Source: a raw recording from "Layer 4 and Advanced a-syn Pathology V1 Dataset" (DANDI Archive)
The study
Alpha-synuclein preformed fibrils, which seed Lewy-like aggregates, were injected into mouse primary visual cortex (V1), and neuronal calcium was imaged there in vivo months later. The collection follows layer 4 activity at 3-6 months and, in another mouse line, advanced pathology.

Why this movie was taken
It is one visual stimulation run of many (labelled DG, read as drifting gratings; stimulus times not stored), in live Scnn1a-Cre:GCaMP8s mouse 1778, 5 months after injection. Whether this mouse got fibrils or was a control is not stated. Two-photon imaging of GCaMP8s, targeted mainly to layer 4 excitatory neurons; it brightens when they fire and does not label aggregates. Left: fluorescence, fixed contrast. Right: dF/F of the same field against each pixel's 30th percentile in this clip, black 0% to white +59%; fine speckle is noise, embossed edges are tissue motion. The clip is 150 frames, 0.4 s apart (0-59.6 s), each averaging 4 raw frames at 10 Hz (raw frames 576-1175 of 1500), so brief events are blurred. Frames were rigidly aligned (shifts up to 4 px), downsized and smoothed; bleaching was not corrected. Spatial scale not recorded; orientation may be rotated or mirrored. Not chosen for its content; it may be uneventful.

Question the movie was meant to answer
During a visual stimulation run, does GCaMP8s fluorescence in this V1 field change, and if so where, when and how strongly?

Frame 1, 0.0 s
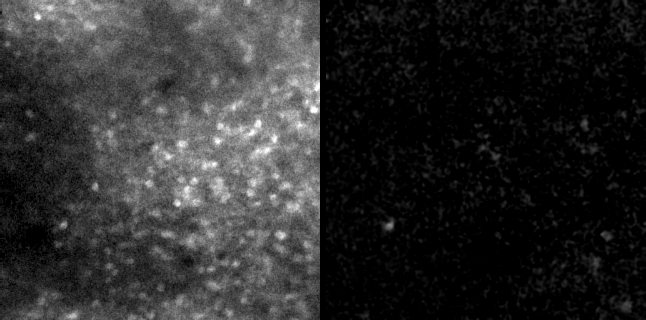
This is layer 4 of a living mouse's primary visual cortex, where mainly excitatory neurons carry GCaMP8s. These cells take input from the visual thalamus and from one another, and pass it chiefly to layer 2/3. When one fires, voltage-gated channels admit calcium, GCaMP8s binds it and brightens, and pumps and buffers then bring the signal down over a fraction of a second to seconds. In healthy V1, drifting gratings drive sparse groups of neurons tuned to orientation, so this run asks which cells respond, when and how strongly. Seeded alpha-synuclein could alter that balance, but this animal's treatment is unknown and aggregates are unlabelled.

Many compact somata sit in a hazy glow that is probably neuropil plus out-of-focus cells. They crowd one half of the field and thin out in a dark flank, where weaker expression, an overlying vessel or a tilted focal plane could each explain the loss; it need not mean cell death.

The population is near its baseline now. One soma at the edge of the dark flank stands clearly above its own resting level, suggesting recent spiking, while a few cells in the denser region are only faintly raised. Many bright somata show no dF/F signal, so their brightness probably reflects indicator level or steady calcium.

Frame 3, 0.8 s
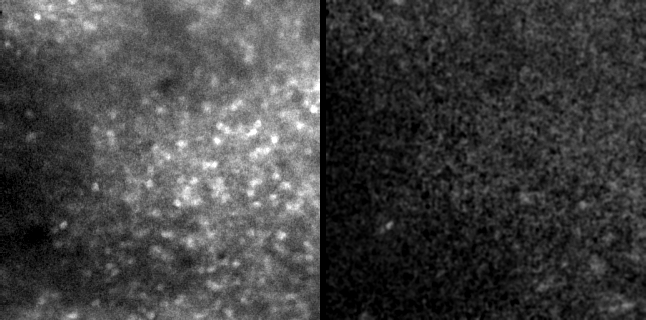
The layer 4 network appears to shift together: between 0.4 and 0.8 s a faint, diffuse GCaMP8s rise spreads across most of the field, after staying near baseline at 0.4 s. It is broad and grainy rather than confined to cell bodies, with only a few somata in the dense lower region slightly above it. That pattern fits neuropil, where calcium enters many labelled dendrites and axons at once, plus blurred light from cells out of focus. The rise is about 11% in dense tissue and 9% in the dark flank, so the flank takes part almost equally; it looks weaker in dF/F partly because dim pixels are damped there.

A grating onset or an arousal change could each drive such a shared rise. The tissue does not shift sideways between these frames, so lateral motion is not the cause, although a small change in focal depth cannot be excluded. Whether the rise lasts or recurs will help separate these.

The soma at the flank edge, raised at the start, stands only about half as far above its surroundings by 0.8 s, consistent with calcium clearance after earlier spiking.

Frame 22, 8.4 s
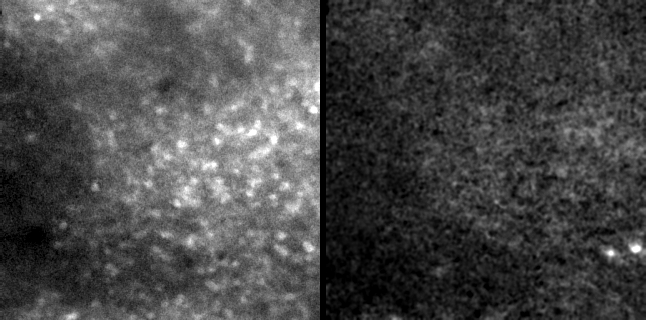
Two neighbouring layer 4 neurons near the edge of the densely labelled region fire strongly by 8.4 s. Both were near baseline through 7.6 s and jumped at 8.0 s; by 8.4 s their somata are about 60-70% above rest, far beyond everything around them. That is too strong and local for tissue motion alone, and probably reflects a burst of spikes in each cell. Shared thalamic or recurrent input, or similar tuning, could recruit them together, but one coincidence cannot show that.

The diffuse rise at 0.8 s did not last: it had faded by 2.0 s, flickered back at 2.4 s, returned around 4.8-6.4 s, ebbed at 6.8-7.2 s and is back now, by about 14% in dense tissue and dark flank alike. Such waxing and waning could be repeated visual drive or drifting arousal. The tissue moved sideways during 4.0-6.0 s and somata look slightly softer then and now, so motion or focus may add to these particular rises.

Other firing is sparse. A different soma brightened briefly at 3.2-3.6 s, while the flank-edge cell rose again at 2.4-2.8 s and, more weakly, at 6.4 s before settling, as if it fired repeatedly.

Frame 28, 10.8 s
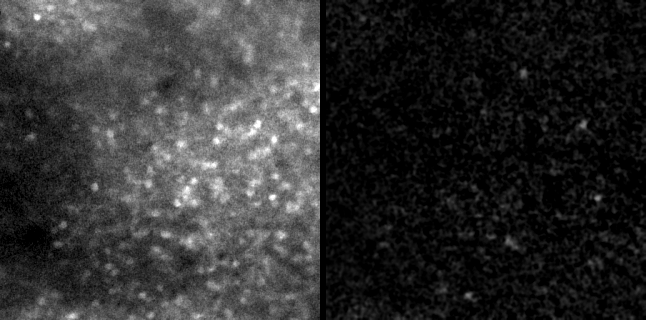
Layer 4 activity passes through a series of different neurons, each active for about a second. The pair active at 8.4 s has lost most of its signal by 9.6 s. One soma in the sparser region begins to rise at 8.8 s, peaks about 60% above rest at 9.2-9.6 s and then falls. Another in the dense region jumps from baseline at 9.2 s and holds a plateau to 10.4 s, suggesting continued spiking. A compact, elongated signal, perhaps two touching cells, peaks at 10.0 s along with two somata farther toward the field's lower edge. By 10.8 s only faint remnants persist, plus one weakly raised cell.

The fast rise and slower decay fit spike-driven calcium entry followed by clearance. The active cells are scattered, as expected from mouse V1's intermixed tuning, but without stimulus times, spontaneous firing is equally possible.

The diffuse signal drops from 8.4 to 8.8 s, returns at 9.6-10.0 s and is gone by 10.8 s. The brief peak at 8.4 s coincides with a small shift and softened somata, so motion may add to it. The longer rise at 9.6-10.0 s comes without any sideways shift and while many cells fire, which fits neuropil drive better.

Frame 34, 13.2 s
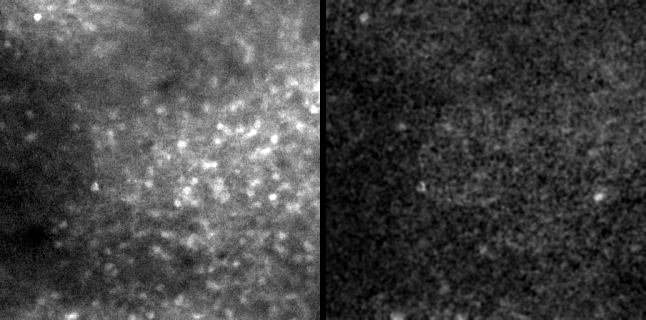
The layer 4 population falls quiet, then brightens broadly. From 10.8 to 12.4 s the last active somata return to baseline: one cell in the dense region stays faintly raised until 12.0 s and is lost by 12.4 s, a slower tail than the earlier one-second decays, perhaps from a few continuing spikes. At 12.0-12.4 s almost no cell or neuropil stands above its resting level.

A diffuse GCaMP8s rise then appears at 12.8 s and strengthens by 13.2 s, reaching 11-12% in dense, sparse and flank tissue alike. Synchronous neuropil input, from a grating or arousal, could do this. The tissue neither shifts nor softens, so lateral motion is unlikely, though a pure depth change cannot be ruled out.

One dense-region soma clearly exceeds that rise at 13.2 s, having been near baseline at 12.8 s, so it probably fired. It is the cell that held the plateau at 9.2-10.4 s, re-recruited about 4 s later, as a repeating drive could do. A soma at the flank border, not the flank-edge cell seen at the start, and a bright cell in the far corner rise less; the former's uneven, ring-like signal makes motion within the frame a possible contributor.

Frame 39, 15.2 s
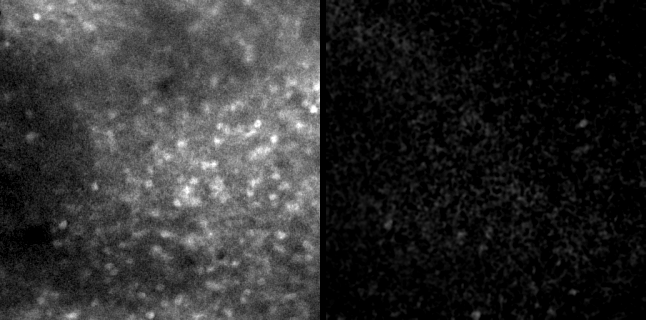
Layer 4 firing continues as a relay of isolated cells while the diffuse signal subsides unevenly. The dense-region soma active at 13.2 s stays strong at 13.6 s and is fading by 14.0 s. A soma in the lower field is up by 13.6 s, holds through 14.4 s and fades by 14.8 s, suggesting a longer spike train. The flank-edge cell that was raised at the start of the clip rises again by 14.4 s and decays slowly, and another soma in the dense region appears at 14.8 s and remains weakly raised now. This staggered timing argues against one shared trigger, although differently tuned cells could follow a changing grating this way.

The separate flank-border soma that rose at 13.2 s stays up at 13.6 s and is back near its surroundings by 14.0-14.4 s, even as the diffuse signal recovers, so brief spiking there looks as likely as motion.

By 15.2 s the background falls to baseline or below across much of the upper dense side, yet persists faintly elsewhere. Local neuropil quieting or a slight tilt in focus could explain that patchiness.

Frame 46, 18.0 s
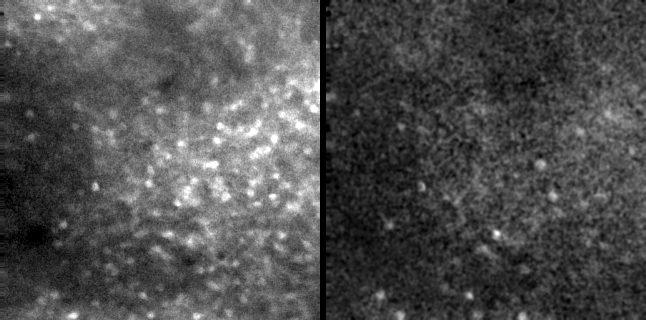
Layer 4 goes from near silence to its broadest recruitment of this interval. At 15.6 s almost every cell sits at baseline. By 16.0 s two dense-region somata have fired, and both are back near background by 16.8 s, when a lower-field cell and several somata at the bottom margin are strong instead. The lower-field cell is weaker at 17.2 s, again consistent with calcium clearance.

At 18.0 s several scattered neurons brighten in one step, having been near baseline at 17.6 s, over a diffuse GCaMP8s rise of about 18% in dense tissue and dark flank alike. One of them is a cell that fired at 16.0 s, so it is re-recruited about 2 s later. The compact, uneven gains across cells suggest real spiking, probably from shared input such as a grating or arousal. The frame's jagged margin shows that the tissue was displaced, but it was displaced just as far at 17.6 s, when the field was still dim, so sideways movement alone does not explain the diffuse rise. The crescent-shaped signal on one soma beside the dark flank, already present at 17.6 s, looks more like displacement than firing.

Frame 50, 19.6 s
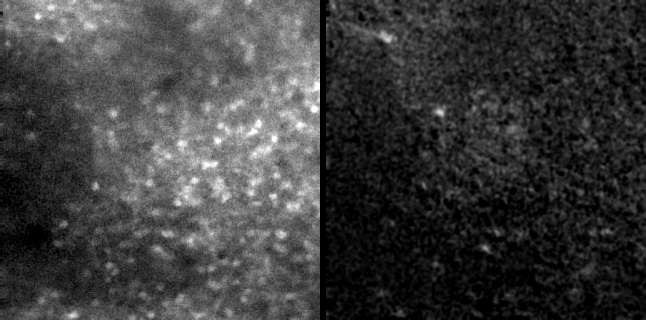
The shared recruitment in layer 4 peaks and then collapses within about a second. At 18.4 s more scattered neurons join those active at 18.0 s, including a soma lower in the dense region, while the weaker dense-region cells are already level or fading. By 18.8 s most have lost much of their signal, consistent with a brief burst followed by calcium clearance. One lower-field neuron differs: strong by 18.4 s, it holds through 19.2 s and weakens only at 19.6 s, so it probably kept spiking after its neighbour stopped.

The diffuse GCaMP8s signal falls too, reaching baseline or below in much of the lower field by 19.6 s. Shared input ending could explain both declines, but focus may add to the diffuse loss. The crescent on the flank-side soma fades at 18.4 s, while the tissue is still displaced, so its cause remains unclear.

At 19.6 s a soma above the dark flank brightens from baseline, probably firing. Another signal in the far corner trails a thin line, possibly a neurite, though streaky texture makes motion a rival explanation.

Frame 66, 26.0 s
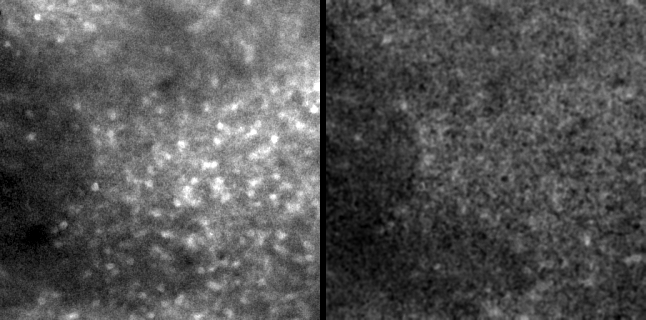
Layer 4 alternates between lulls and shared brightening, and the brightenings now come about every 4 s. The far-corner signal, streaky at 19.6 s, becomes a compact soma about 50% above rest at 20.0 s and fades over the next second, so it was probably a real burst; the soma above the flank clears over the same time. A few scattered cells rise at 21.2 s. A diffuse rise of about 10% sweeps the field at 22.4 s, when the flank-edge soma from the start stands well above it and then decays by 23.6 s. By 24.0-24.8 s nearly all cells and neuropil lie at or below resting level, fitting a pause between stimuli or low drive.

One dense-region neuron, active earlier at 9-10 and 13 s, fires again at 25.2 s. By 26.0 s a diffuse GCaMP8s rise, among the strongest yet, reaches 17-21% in dense, upper and flank tissue, with few somata clearly above it. The tissue is neither shifted nor softened. Peaks near 10, 13-14, 18, 22 and 26 s suggest a repeating drive, perhaps a grating cycle, reaching the neuropil; in layer 2/3, gratings drive neuropil more reliably than nearby somata [PMC5519560]. A depth change cannot be excluded.

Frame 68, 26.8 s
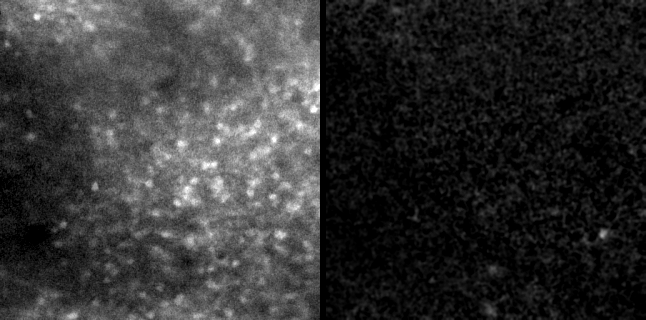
The broad brightening across layer 4 collapses within 0.8 s, leaving a few neurons in the lower field as the only clear activity. The diffuse GCaMP8s signal weakens at 26.4 s, mainly in the lower part of the dense tissue, then falls close to baseline everywhere by 26.8 s. Synchronous neuropil input that stopped could decay this fast: about half of the signal above the quietest level remains 0.4 s later, and GCaMP8s can halve in about 0.2 s in fly neurons [PMC10060165]. The near-simultaneous loss in sparse and dense tissue would also suit a depth change, but the tissue does not shift sideways.

Local firing follows its own timing. Two somata near the bottom margin stand out at 26.4 s, just as the shared signal wanes, and are faint by 26.8 s, consistent with brief spiking and calcium clearance. A weakly raised cell farther into the dense side is lost over the same step, while a separate neighbour becomes the strongest signal by 26.8 s. Its compact gain against a dimming background points to real spiking.

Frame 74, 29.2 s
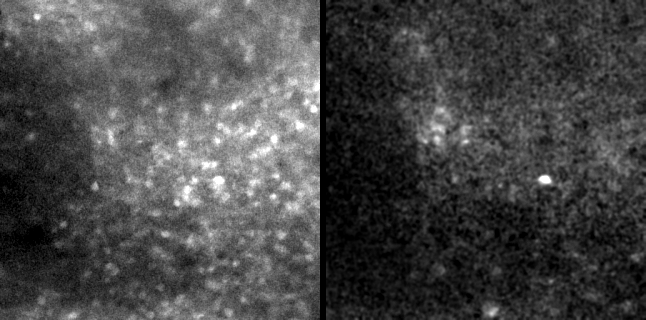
Layer 4 drops into another deep lull, then one neuron and a local cluster fire as the field brightens. The cell that dominated the lower field at 26.8 s has cleared most of its calcium by 27.2-27.6 s, confirming a brief event. A soma at the bottom margin stays weakly raised until about 27.6 s and nearly vanishes by 28.4 s. At 28.0-28.4 s almost everything lies at or below resting level, a synchronous dip that could be low shared drive or a focus change.

The diffuse GCaMP8s signal returns on the densely labelled side at 28.8 s, then spreads widely by 29.2 s. One dense-region soma jumps from near baseline to the top of the dF/F range within 0.4 s, probably a strong spike burst, and the bottom-margin cell brightens again.

A patchy group of somata beside the flank border rises with it, each about 40-50% above rest. The tissue neither shifts nor softens in this frame, and the gain is concentrated in distinct cell bodies in one neighbourhood, so shared local input is likelier than refocusing, though a local depth change is not excluded.

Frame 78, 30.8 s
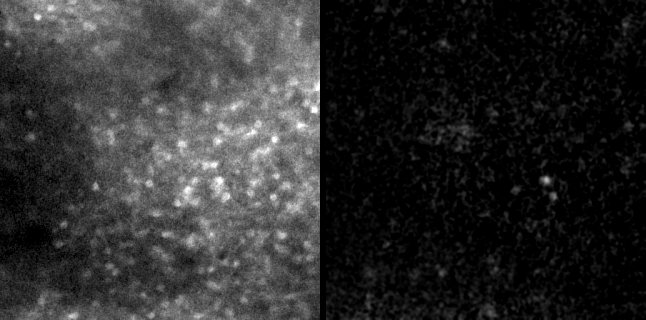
One layer 4 neuron sustains a strong response while the shared signal around it rises and collapses. The dense-region soma that jumped at 29.2 s stays at the top of the dF/F range through 30.4 s, is still clear at 30.8 s and falls below a neighbour's earlier level only from 31.2 s. A plateau of more than a second suggests continued spiking, perhaps to a preferred grating, before calcium clearance. An adjacent soma stands out only at 30.4 s and remains raised at 30.8 s, so the two were probably driven at different moments.

The group beside the flank border keeps its signal at 29.6 s as the surrounding tissue dims, and one member peaks at 30.0 s, about 55% above rest, while others fade. This separate timing supports real firing in neighbouring cells.

The diffuse GCaMP8s signal strengthens at 30.0 s to about 21% in dense tissue and dark flank alike, 4 s after the previous peak, and falls to baseline or below almost everywhere by 30.8 s. Somata look softer and the texture streaky at 30.0 s, so slight motion may add there. Neuropil drive ending together could produce the fall.

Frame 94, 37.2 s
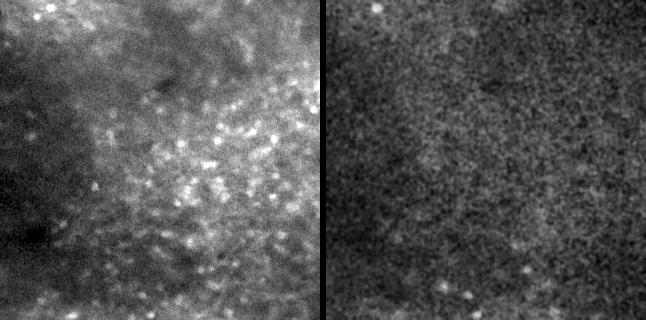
Layer 4 passes through near-silent periods separated by shared brightenings, and only the last comes with clear somatic firing. Of the two adjacent dense-region neurons raised at 30.8 s, the brighter is still weakly up at 32.0 s and almost gone by 32.8 s, a slow tail that suggests residual calcium or a few late spikes; one cell of the flank-border group also lingers to 32.0 s. The population then sits at or below resting level.

From 33.6 to 35.2 s a diffuse GCaMP8s rise flickers, peaking at 33.6, 34.4 and 35.2 s with few somata above it, and it is gone by 36.0 s. A stronger one is present at 37.2 s, reaching 16-23% in dense tissue and dark flank. Neither the 35.2 nor the 37.2 s frame is displaced relative to the dim frames around it, so lateral motion does not explain them. Repeated visual drive or arousal acting on neuropil fits better, with depth changes still possible.

At 37.2 s a far-corner neuron and several lower-field somata stand compactly above this background, having been quiet at 36.0 s. They probably fired, perhaps through shared input.

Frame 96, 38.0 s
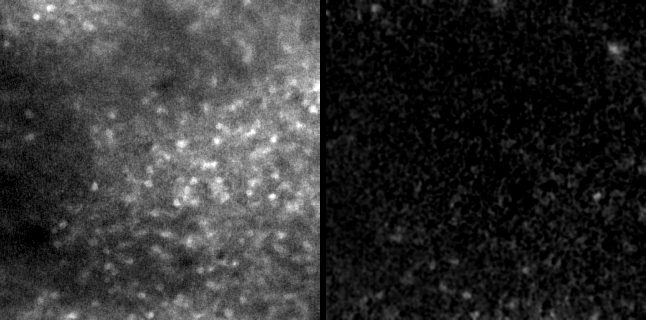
The shared brightening across layer 4 collapses within 0.8 s, while one neuron rises against it. The diffuse GCaMP8s signal has already weakened by 37.6 s and lies at or below resting level almost everywhere by 38.0 s, in dense and sparse tissue alike. Relative to the quietest level, about two thirds remains at 37.6 s and 40% at 38.0 s, a decline slow enough for GCaMP8s to follow if neuropil drive ended together; a depth change is a weaker rival.

The neurons active at 37.2 s mostly quieten. The far-corner cell fades stepwise to a trace and one lower-field soma holds through 37.6 s before dropping out, consistent with calcium clearance after brief firing. Several other somata, including one dense-region cell, appear faintly only at 37.6 s, too briefly to separate weak spiking from motion.

A cell in the sparser tissue above the dense region, barely raised at 37.6 s, becomes the strongest signal by 38.0 s. It probably spiked, and its soft outline suggests that it lies slightly out of focus. A second dense-region soma also stays weakly up.

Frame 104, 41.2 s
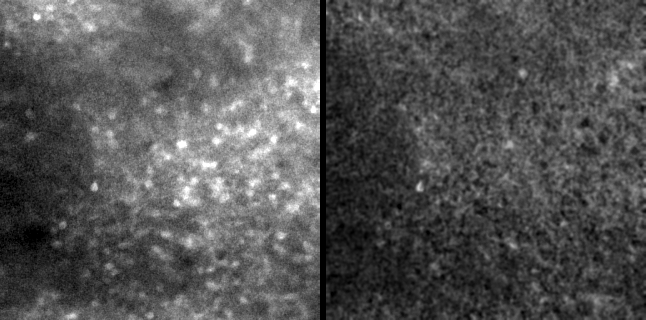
Layer 4 moves from scattered, brief firing into another strong shared brightening. The cell above the dense region that led at 38.0 s is already fading by 38.4 s and lost by 39.2 s, consistent with calcium clearance after a short burst. A few lower-field somata stand out mainly at 38.4 s. A cell at the bottom margin rises by 39.6 s, remains up at 40.0 s as the background falls, and is nearly gone by 40.8 s; that independence makes real spiking likely.

The diffuse GCaMP8s signal rises at 39.2 s, drops by 40.0 s, returns by 40.8 s and strengthens sharply by 41.2 s, 4 s after the 37.2 s peak, to about 17-20% in dense, upper and flank tissue. Several dense-region somata leave dark pockets in dF/F because tissue between cells brightens by about 19% but bright cell bodies by only about 15%. Quiet somata inside active neuropil would look like this, although a slight displacement in this frame may contribute.

A dense-region soma weakly raised since 40.8 s probably fired. The compact signals at the flank border and in the sparse tissue appear only with the shared rise, so spiking and movement into focus remain hard to separate.

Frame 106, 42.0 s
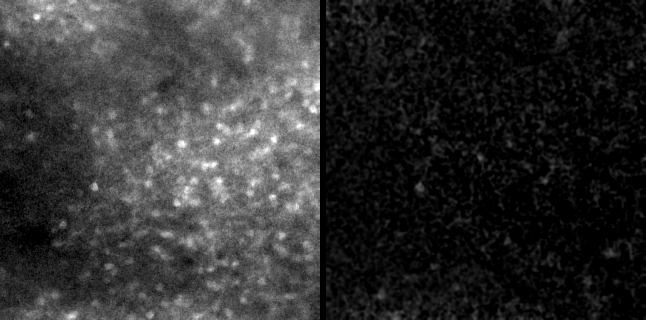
The shared brightening in layer 4 drains away in two steps, with no strong new firing to replace it. The diffuse GCaMP8s signal is clearly weaker at 41.6 s and near or below resting level across dense and sparse tissue by 42.0 s. Neuropil input could switch off this fast. The dark pockets around dense-region somata linger at 41.6 s and disappear with the rise, as expected if quiet cell bodies sat inside brighter neuropil; a return of the imaging plane would look similar.

The compact signals separate as the background falls. The sparse-tissue cell is almost lost within 0.4 s, quicker than most earlier decays, so movement into focus remains possible there. The flank-border soma fades more gradually and still shows a trace at 42.0 s, which favours some real spiking followed by calcium clearance. The dense-region soma raised since 40.8 s also dims stepwise. Near the dense side's outer edge, one neuron already rising at 41.2 s stands out at 41.6 s while its neighbours fade, probably a brief burst, and is only a trace by 42.0 s.

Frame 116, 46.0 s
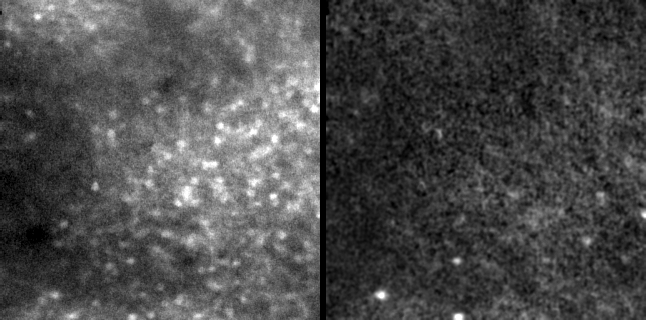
Layer 4 emerges from a lull of about 3 s with staggered firing in a few neurons and another broad brightening. After a faint dense-region cell at 42.4 s, no soma stands out clearly from 42.8 to 44.8 s; a faint diffuse rise at 43.2 s is gone by 43.6-44.0 s, when almost everything lies at or below resting level.

By 45.2 s one lower-field soma has jumped from baseline to more than 80% above rest, the strongest response so far, while the shared GCaMP8s rise is still modest, so a spike burst is the likely cause. It dims through 45.6 and 46.0 s as calcium clears. Two somata at the bottom margin do the reverse, modest at 45.2 s, strong by 45.6 s and about 65-75% above rest at 46.0 s, so shared input, if present, recruits these cells with different timing. A bright soma cut by the dense side's outer edge climbs with them.

The diffuse signal also strengthens by 46.0 s, by a similar 14-18% in dense, lower and flank tissue. Synchronous neuropil drive could explain it, but the tissue shifts and somata soften in this frame, so focus or motion remains a rival. Two weaker dense-region cells may have fired.

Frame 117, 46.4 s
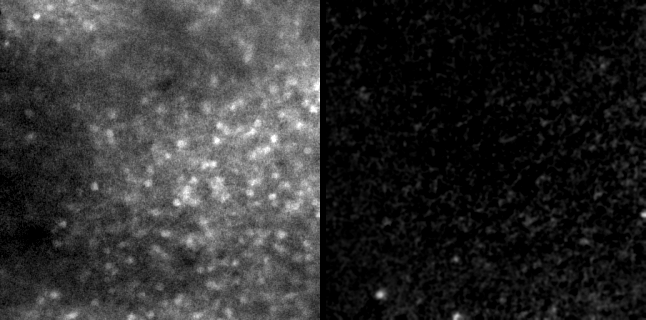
The shared brightening across layer 4 drops steeply within one 0.4 s step, leaving a few neurons still holding calcium. The diffuse GCaMP8s signal falls to resting level or below in dense tissue, sparse tissue and flank alike, while the two somata near the bottom margin dim only partly. Strongly driven somata can clear calcium more slowly than fine neurites, so different decay rates do not by themselves mean motion. Measured from the quietest level, about 40% of the diffuse signal remains, a fall GCaMP8s could follow. Even so, the tissue moved and softened at 46.0 s and is back in place now, so the imaging plane probably contributed.

The soma at the dense side's outer edge stays compact and well above its surroundings without that background, so real spiking there now looks likelier than motion. The lower-field cell that peaked at 45.2 s is down to a weak remnant, consistent with calcium clearance. The two weak dense-region cells nearly vanish with the shared signal, so their firing remains doubtful.

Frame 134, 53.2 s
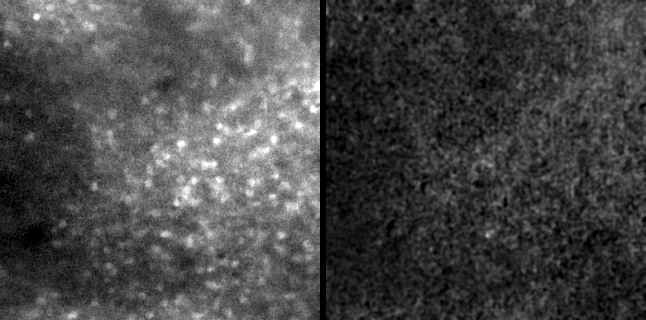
Layer 4 alternates between near silence and shared brightening, with several neurons firing strongly in between. By 47.6 s the outer-edge soma active at 46.4 s is near baseline and the bottom-margin pair is down to traces, consistent with calcium clearance. Almost everything else is at or below resting level then, and again at 52.0-52.4 s.

A modest diffuse GCaMP8s rise at 48.8 s comes with a few weak lower-field somata, and the outer-edge soma fires again, about 30% above rest at 49.2 s as that background falls. The main recruitment follows at 50.0-50.4 s: a flank-border soma reaches nearly 50% above rest, with a lower-field cell and two or three dense-region cells, over a diffuse rise that favours upper and outer tissue. The flank-border soma is still up at 50.8 s. Two upper- and outer-tissue cells brighten at 51.2 s, one of them outlasting 51.6 s.

At 53.2 s the diffuse rise returns nearly field-wide, by about 13% in dense tissue and flank, with only one lower-field soma weakly above it. The tissue sits one pixel or less from its usual position in bright and dim frames alike, so sideways displacement does not account for the brightening. Repeated drive of neuropil fits, though the uneven gradient at 49.6-50.8 s may include a tilt in focus.

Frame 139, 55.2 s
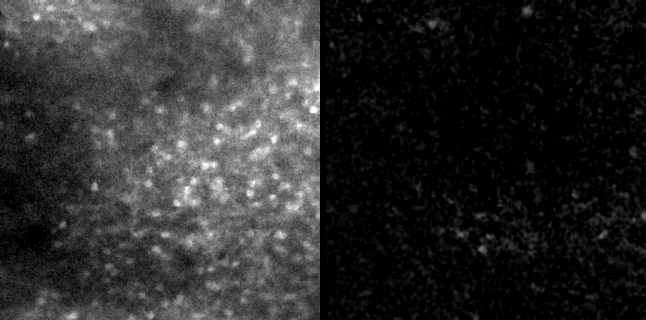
Layer 4 ends another shared brightening while a few neurons fire on their own schedules. A soma at the flank border stands out by 53.6 s and stays up through 54.4 s, even as the surrounding background falls and recovers. It is faint at 54.8 s and lost now, so modest spiking followed by calcium clearance is likely.

The diffuse GCaMP8s signal strengthens at 53.6 s, drops in the dense outer tissue at 54.0 s while persisting above it, returns at 54.4 s, then falls almost everywhere by 55.2 s. The fairly straight boundary at 54.0 s suits movement during scanning better than regional neuropil silencing, though shared drive may still contribute to the longer rise.

At 54.4 s a compact lower-field soma jumps above the background, with weaker cells nearby and at the bottom margin. The first holds into 54.8 s and has largely cleared by 55.2 s. Two neurons in the upper tissue are clearest at 54.8 s, one of them a cell already active at 51.2 s and weakly raised at 53.6 s, and both remain weakly up without the background, which favours real firing.

